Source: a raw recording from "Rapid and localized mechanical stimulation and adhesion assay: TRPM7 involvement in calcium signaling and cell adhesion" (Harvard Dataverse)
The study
The authors vibrate a glass probe on a soft gel beside single human umbilical vein endothelial cells (HUVECs) and record intracellular calcium. One series varies the gel coating (full, low or no fibronectin); another compares TRPM7 siRNA with non-targeting siRNA.

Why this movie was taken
It is one of many recordings in the coating series, made to compare cells across coatings; it was not chosen for what it shows. The 20 kPa polyacrylamide gel had 5% of the normal fibronectin and no crosslinker; no siRNA; 37 °C. Left: DIC. Right: same field, YPet/ECFP ratio of the Cameleon calcium sensor, higher meaning more calcium (log scale: blue ≤1.5, cyan 2.0, green 2.7, yellow 3.7, red ≥5). Brightness follows sensor fluorescence; colour in dim areas is unreliable. 40x widefield; about 0.4 µm per pixel (inferred). There are 24 unevenly spaced frames over 520 s: frames 1-5 every 30 s (0-120 s), a pause, then frame 6 at 244 s, mostly 10 s steps to 370 s, then 30 s steps. The stimulus (about 207 Hz, probe set about 6 µm from the cell edge, then lifted) fell in the pause; its exact time and position are not recorded and the vibration is not filmed. No bleach or drift correction.

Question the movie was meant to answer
Does the calcium ratio in the cell differ before and after the stimulus, and if so where and for how long?

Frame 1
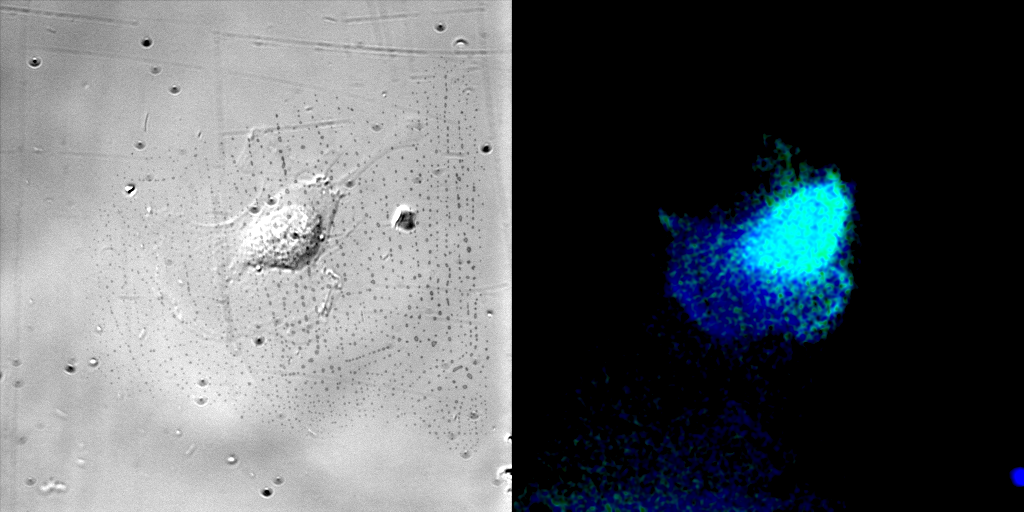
This is a single human endothelial cell, the type that lines vessels and senses flow and stretch, attached to a soft gel through integrins bound to fibronectin. At rest, such cells hold cytosolic calcium near 100 nM by pumping it out and into the endoplasmic reticulum. Force can raise it by opening membrane channels, with TRPM7 the candidate tested in this study, or by triggering IP3-driven store release. Calcium binding folds Cameleon and raises FRET, so the ratio reports calcium. The experiment asks whether gel vibration reaches the cell well enough to trigger that response; with only 5% fibronectin, there are probably fewer adhesions to carry the force.

The cell now looks quiet. Its thick, granular body around the nucleus holds a nearly even ratio of about 2, with no hot spot or wave, and only a slightly higher rim on the side facing away from the broad lamella. That lamella spreads thinly below and to one side, and a few slender processes reach outward, so the cell is attached and partly spread. The lamella reads lower, but so little sensor lies in its thin cytoplasm that this cannot be taken as lower calcium. One frame gives a starting level, not yet proof of a steady baseline.

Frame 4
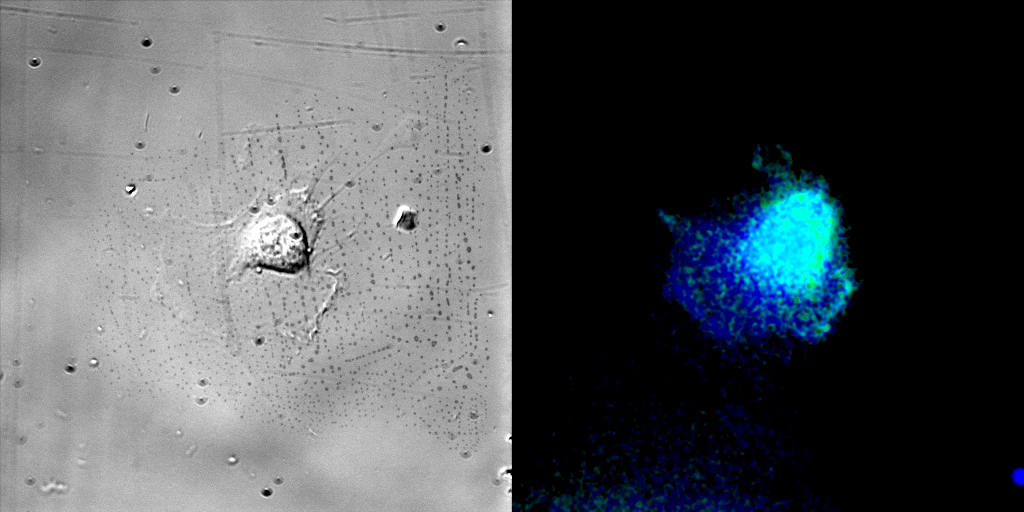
The cell is pulling its thick body inward while its calcium stays at the resting level. Over these four frames (about 90 s by the stated 30 s spacing), the elongated body shortens into a compact, steep-sided mound. Its end opposite the lamella draws back, baring thin strands that are probably retraction fibres still stuck to the gel. Both DIC and the sensor outline show this, so it is not only a focus shift. Meanwhile the lamella edge beside the body raises a longer, sharper ridge, probably an actin ruffle, so the cell is retracting on one side and remodelling its edge on another.

The body's ratio remains near 2, with no wave or spike. Myosin contraction through Rho and ROCK, which needs no global calcium rise, could drive this; weak adhesion on sparse fibronectin may let the body give way. The slightly higher rim and ruffle are too small and too dim to call local calcium signals. Calcium is steady before the stimulus, but shape is not, so later movement alone cannot be credited to vibration.

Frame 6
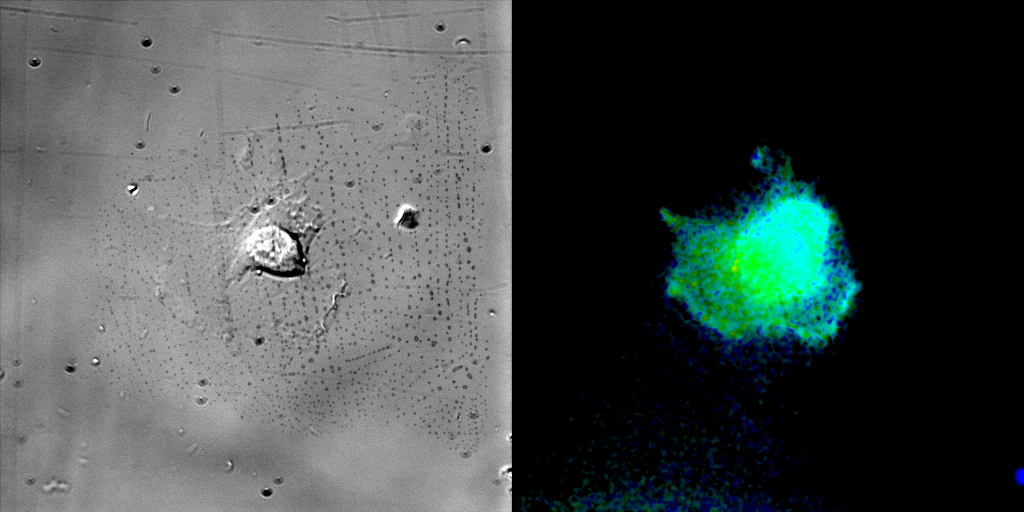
The cell has raised its cytosolic calcium, most strongly in the lamella and the adjoining side of the body. Frame 5 (120 s), the last before the pause, still shows a resting body near 2. The current frame is frame 6, so its true time is 244 s and the stimulus fell within the gap. The lamella has gone from about 1.6 to 2.3-2.4 and the lamella side of the body from about 1.8 to 2.4, while the ruffled margin reaches only about 2.0 and the body core and far rim rise by roughly 5%, to 2.1.

The rise fits mechanically driven entry, IP3-driven release, or both. In HUVECs on fully coated gels, vibration raises calcium through stretch-activated entry that then triggers IP3-dependent store release across the cell; blocking PLC or emptying the stores leaves mainly a local response near the probe [PMC3203865]. This one-sided rise resembles such a local response, but the probe position is unknown. ATP released by the disturbance or a spontaneous transient remain possible, and TRPM7 is not tested here.

The body has rounded further, continuing its earlier retraction. Neither movement nor a background shift explains the rise: it spans the whole lamella, and stray signal outside the cell is still about as strong as just before the pause.

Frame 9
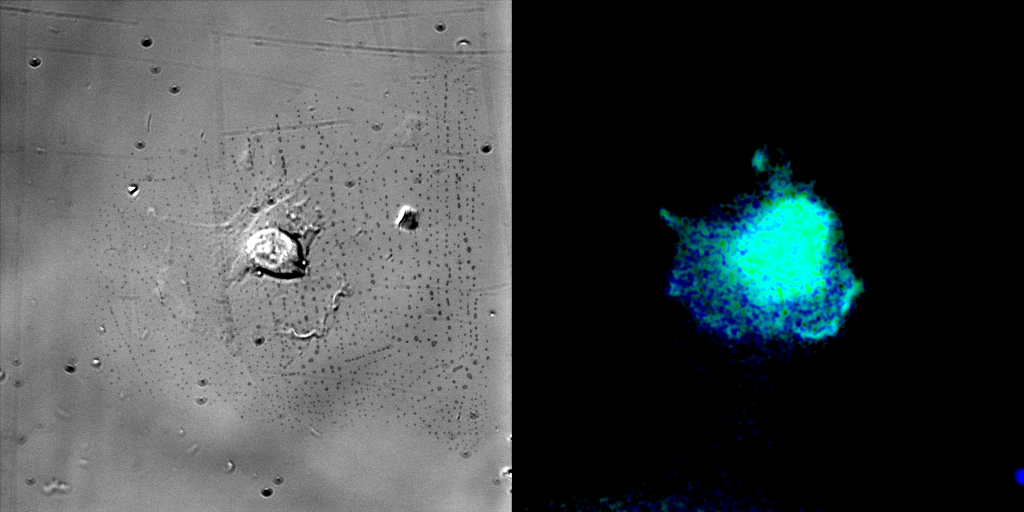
The cell is clearing its calcium, so the rise was a transient. These frames run from 250 to 270 s. The lamella and the lamella side of the body fall together: from about 2.4 at 244 s, roughly half the excess is gone by 260 s, and at 270 s they read about 1.8-1.9 and 2.05. That erases most of the gradient. The lamella still reads above its pre-stimulus 1.6, but stray signal outside the cell faded over the same frames and could account for some of this.

The signal reaches the edges late. While the main lamella is already falling, the ruffled margin climbs from about 2.0 to 2.15 at 250 s, and the tip of a slender process on the other side also brightens, before both fall by 270 s. Calcium or a messenger such as IP3 probably spread outward through the lamella, so at 244 s the main lamella was near or past its peak and the margins were not. Sensor is sparse there, which limits confidence.

Removal now outpaces entry and release, probably through plasma membrane pumps, exchangers and SERCA; the decay cannot tell which source raised calcium. The ruffle meanwhile re-forms a sharp ridge along its lower limb, while the body hardly changes shape or place. Because ruffling began before stimulation, calcium may have boosted it but did not start it.

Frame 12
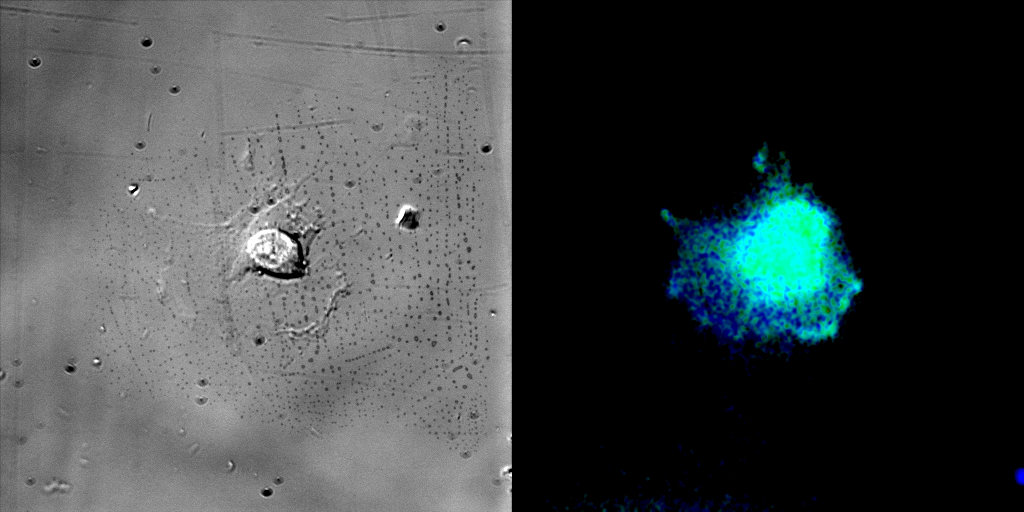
The cell has reached a new steady calcium level close to its pre-stimulus one, so removal again balances entry and release. From 280 to 300 s the body stays near 2.1 and the lamella near 1.8-1.9, with only pixel-scale flicker and no second rise. Both sit slightly above the 2.0 and 1.6 seen before the pause. A small residual leak or store-operated entry could do this, but background and sensor drift are not corrected, so I would not call it calcium. The clear rise was therefore sampled from 244 to 260 s, and was nearly over by 270 s: at least 16 s, plus an unknown time in the pause. The absence of a further rise argues against a large sustained entry or repeated IP3-driven oscillations so far, but identifies no source.

The ruffle goes on remodelling without a matching calcium change. Its lower limb softens from a sharp ridge into a broader, wrinkled band, probably as its actin turns over and the fold relaxes onto the lamella. By 300 s a faint curved fold also begins to rise between the ruffle's upper end and the body. The body remains rounded, so calcium recovery has not brought respreading.

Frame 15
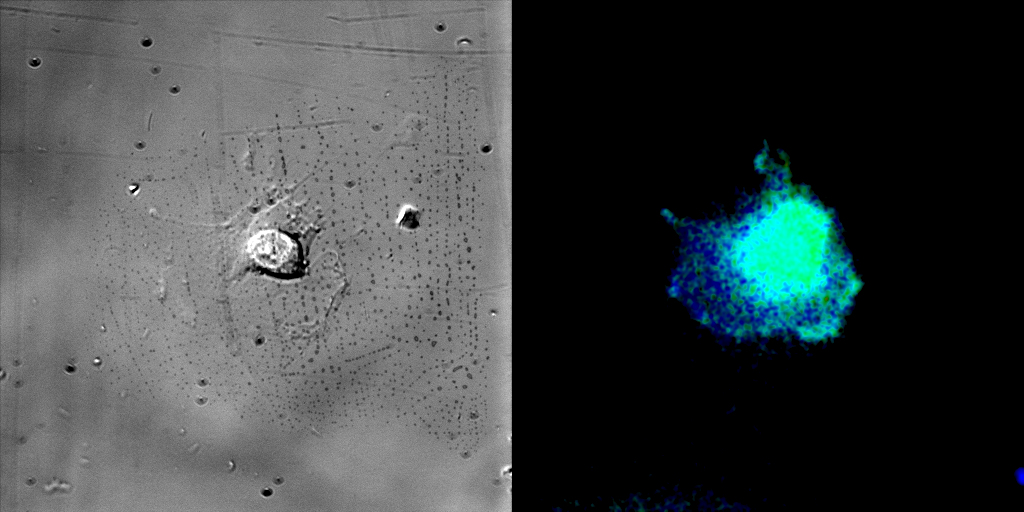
The cell keeps its calcium close to rest while its margin raises a new fold. Over 310-330 s, up to 86 s after the first raised frame, the body stays near 2.15 and its far rim near 2.2, a few percent above the previous frames and too small to call a signal; the lamella stays low, easing toward 1.75. A single transient with no second rise fits a brief entry or release event that ended, after which the pumps need only balance the resting leak. It still cannot separate channel entry from store release, and events shorter than 10 s could be missed.

Between the ruffle's upper end and the body, the faint curved fold sharpens into an arch by 320-330 s, in a place where the earlier ridge did not run. Actin is probably assembling there to lift a curved membrane sheet, much as circular dorsal ruffles do when they form [PMC5481797]. Meanwhile the older ridge along the edge thins and its lower limb breaks into wrinkles, so the cell is building one fold as it takes down another, without a detectable calcium change. The body stays rounded and does not respread.

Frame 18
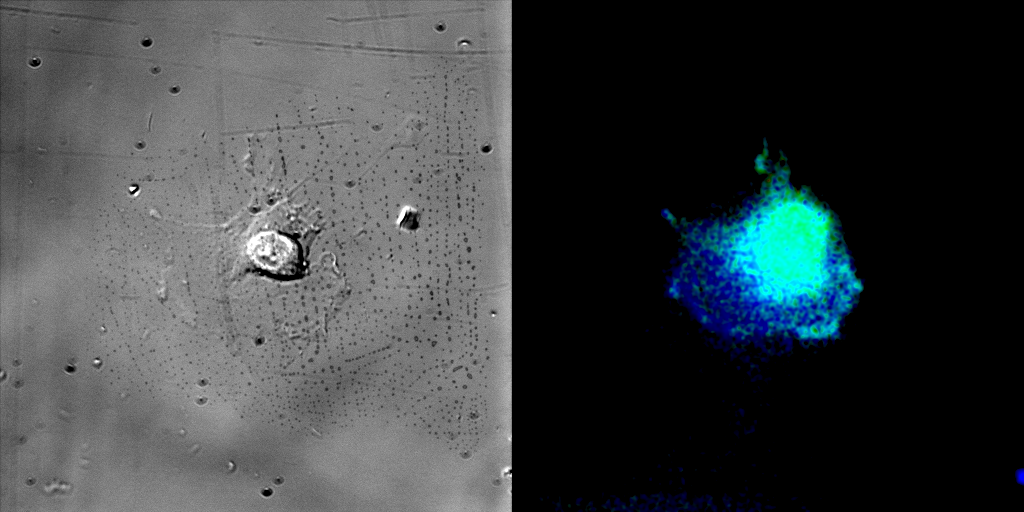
The cell still holds its calcium near the resting level, now about two minutes after the first raised frame (340-360 s). The body stays at about 2.1-2.2 with the same slight lift at its far rim, and no wave or second transient appears. In the last frame the lamella drops from about 1.8 to 1.6, its pre-stimulus value, and the ruffled margin and lamella side of the body dip with it. Faint low-ratio signal reappears outside the cell in the same frame, so a background shift probably explains much of this; it cannot be read as a real fall in calcium.

The new fold beside the body closes and begins to contract. At 340-350 s the arch becomes a nearly complete loop, roughly 10 µm across, and by 360 s it is narrower and tighter. This growth, closure and contraction resembles a circular dorsal ruffle, whose ring shrinks and collapses and can take in fluid [PMC5481797]; DIC alone cannot show whether any membrane is sealed. The older edge ridge and the wrinkled lower band grow fainter, except for a short straight fold at the lower corner of the margin. None of this is matched by a calcium rise. The body stays rounded, so the cell has not regained its earlier spread form.

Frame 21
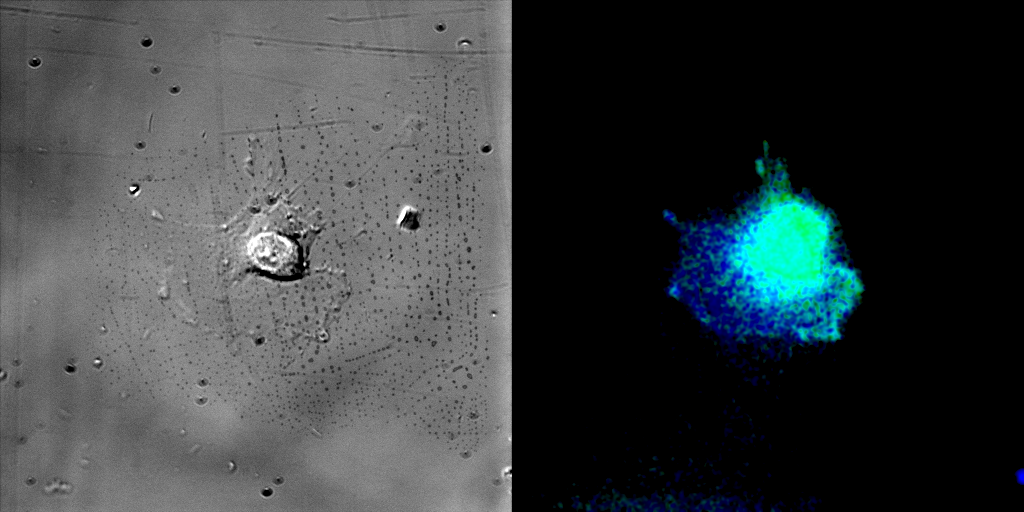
The cell keeps its calcium near rest, now about three minutes after the first raised frame (370, 400 and 430 s). The body reads slightly higher at 400 s, about 2.2 against 2.1 before and after; this small, cell-wide shift in one frame fits flicker or baseline drift better than a second transient. The lamella partly recovers from its dip at 370 and 400 s, then eases to about 1.7, a change too small to separate from background drift.

The cell's folds collapse and curl. Beside the body, the loop contracts further at 370 s and by 400 s has fallen into a low, wrinkled line; the sensor now marks a clearer lobe there, so cytoplasm probably filled the margin as the folded actin came apart. At the lower corner of the margin, the short straight fold bends into a hook at 400 s and closes into a ring about 5 µm across at 430 s. A curling ruffle that meets itself or the surface beneath is one way macropinosomes form, but unsealed cups can also collapse back [PMC8355319], and DIC cannot tell these apart. These events proceed without a calcium rise large enough to detect. The body remains rounded, so resting calcium has still not been followed by respreading.

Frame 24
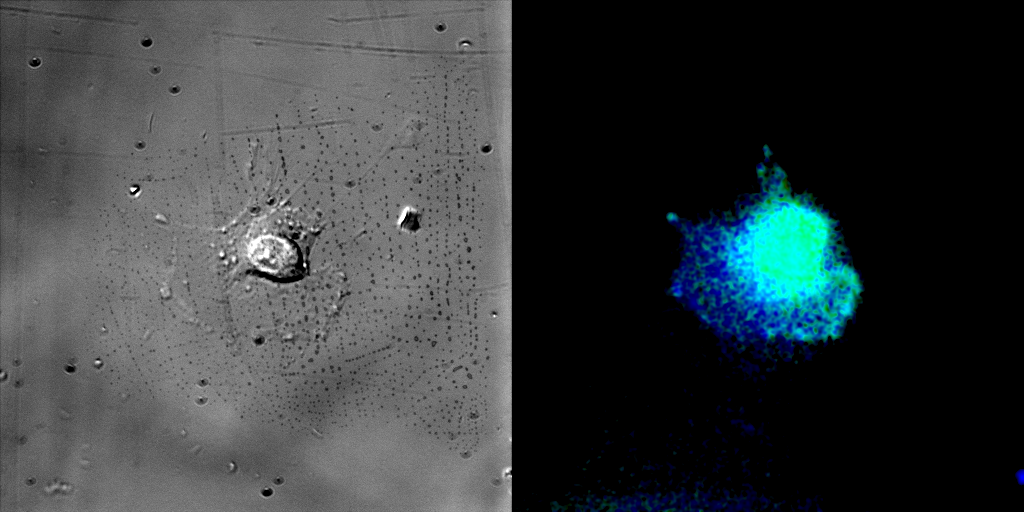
The cell ends the recording at near-resting calcium, with its body at about 2.1 and the same slight lift at its far rim. The lamella stays low, near 1.7, with no second transient. Pumps and leak have thus stayed roughly balanced for about four minutes since recovery (true time now 520 s).

The cell is still remodelling at its edges. The ring at the corner of the margin has already broken into a small clump by 460 s, so it may have been taken in, or more simply collapsed back. Ruffling has not ended: short new folds thicken on the lower edge and on the side margin by 490-520 s, and sensor brightens at the same spots, so cytoplasm is probably being lifted into them. On the lamella side of the body, small rounded structures grow in number and contrast, probably vesicles or small blebs. The strands on the retracted side thin and their sensor signal becomes beaded, probably as cytoplasm drains inward. The body does not respread.

Calcium therefore differs after the stimulus: it is raised in the lamella and adjoining body from 244 to 260 s, and back near baseline by 270 s, with a small offset that drift could explain. The hidden onset and single cell leave vibration a plausible cause, not a proven one, and TRPM7 untested here.

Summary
This endothelial cell keeps resting cytosolic calcium low because pumps balance leak, and it raises calcium when channels or stores open. From 0 to 120 s its body ratio stayed near 2 while it drew its elongated body into a compact mound, leaving strands behind and raising a ruffle on its lamella. Actomyosin contraction against weak adhesion on sparse fibronectin probably drove this, before any stimulus. At 244 s, after the unfilmed stimulus, calcium was raised in the lamella (from about 1.6 to 2.3-2.4) and the adjoining body (from 1.8 to 2.4), while the body core and far side rose only about 5%. The ruffled margin and a process tip were still rising at 250 s as the main lamella began to fall, so the signal probably spread outward. By 270 s the cell had largely cleared it, probably through plasma membrane pumps, exchangers and SERCA. No second transient was sampled up to 520 s. Meanwhile the edge kept ruffling near resting calcium: an arched fold rose beside the body, closed into a loop and collapsed by 400 s, another fold curled into a ring at 430 s, and small new folds appeared by the end. The body had stopped retracting by 244 s, stayed rounded and never respread.

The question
Partly. Calcium differs after the stimulus: frames 1-5 (0-120 s) show a steady cell, and frame 6 (244 s) shows a rise across the lamella and the lamella side of the body. It is still clear at 260 s and nearly gone by 270 s, so it lasted at least 16 s plus an unknown time in the pause. Later the body reads about 5-8% above its starting ratio and the lamella about 5-15%; without bleach correction and with a changing background, I would not call this lasting calcium elevation. In HUVECs on fully coated gels, vibration opens stretch-activated entry and then IP3-dependent release, and a response confined near the probe is the pattern left when release is blocked [PMC3203865]. The one-sided rise here resembles that local pattern, but the hidden onset, peak and probe position leave entry site and cause open, and one cell cannot compare coatings.

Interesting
1. The cell retracted before stimulation and stayed rounded after calcium recovered. Weak adhesion could be yielding to myosin tension, or the cell could be stressed by imaging. The retraction is clear, its cause uncertain. Compare unstimulated cells on full and low fibronectin, with ROCK inhibition, traction force imaging and reduced light.

2. The rise was strong in the main lamella, late at the ruffled margin and process tip, and slight in the body core and far side. Local entry might have spread without much store release, or the far side might already have recovered by 244 s. I have low to moderate confidence, because the margins are dim and the background shifts. Test with imaging through the stimulus at a known probe position, a membrane-targeted sensor, calcium-free medium and store depletion.

3. Ruffling began before the calcium rise and went on after it: one fold closed into a loop and contracted, as circular dorsal ruffles do, and another curled into a ring within about 60 s. Ruffle turnover may not need a global calcium rise, and it may form macropinosomes. The sequence is clear, fluid uptake a guess. Test with LifeAct, fluorescent dextran uptake and BAPTA loading.

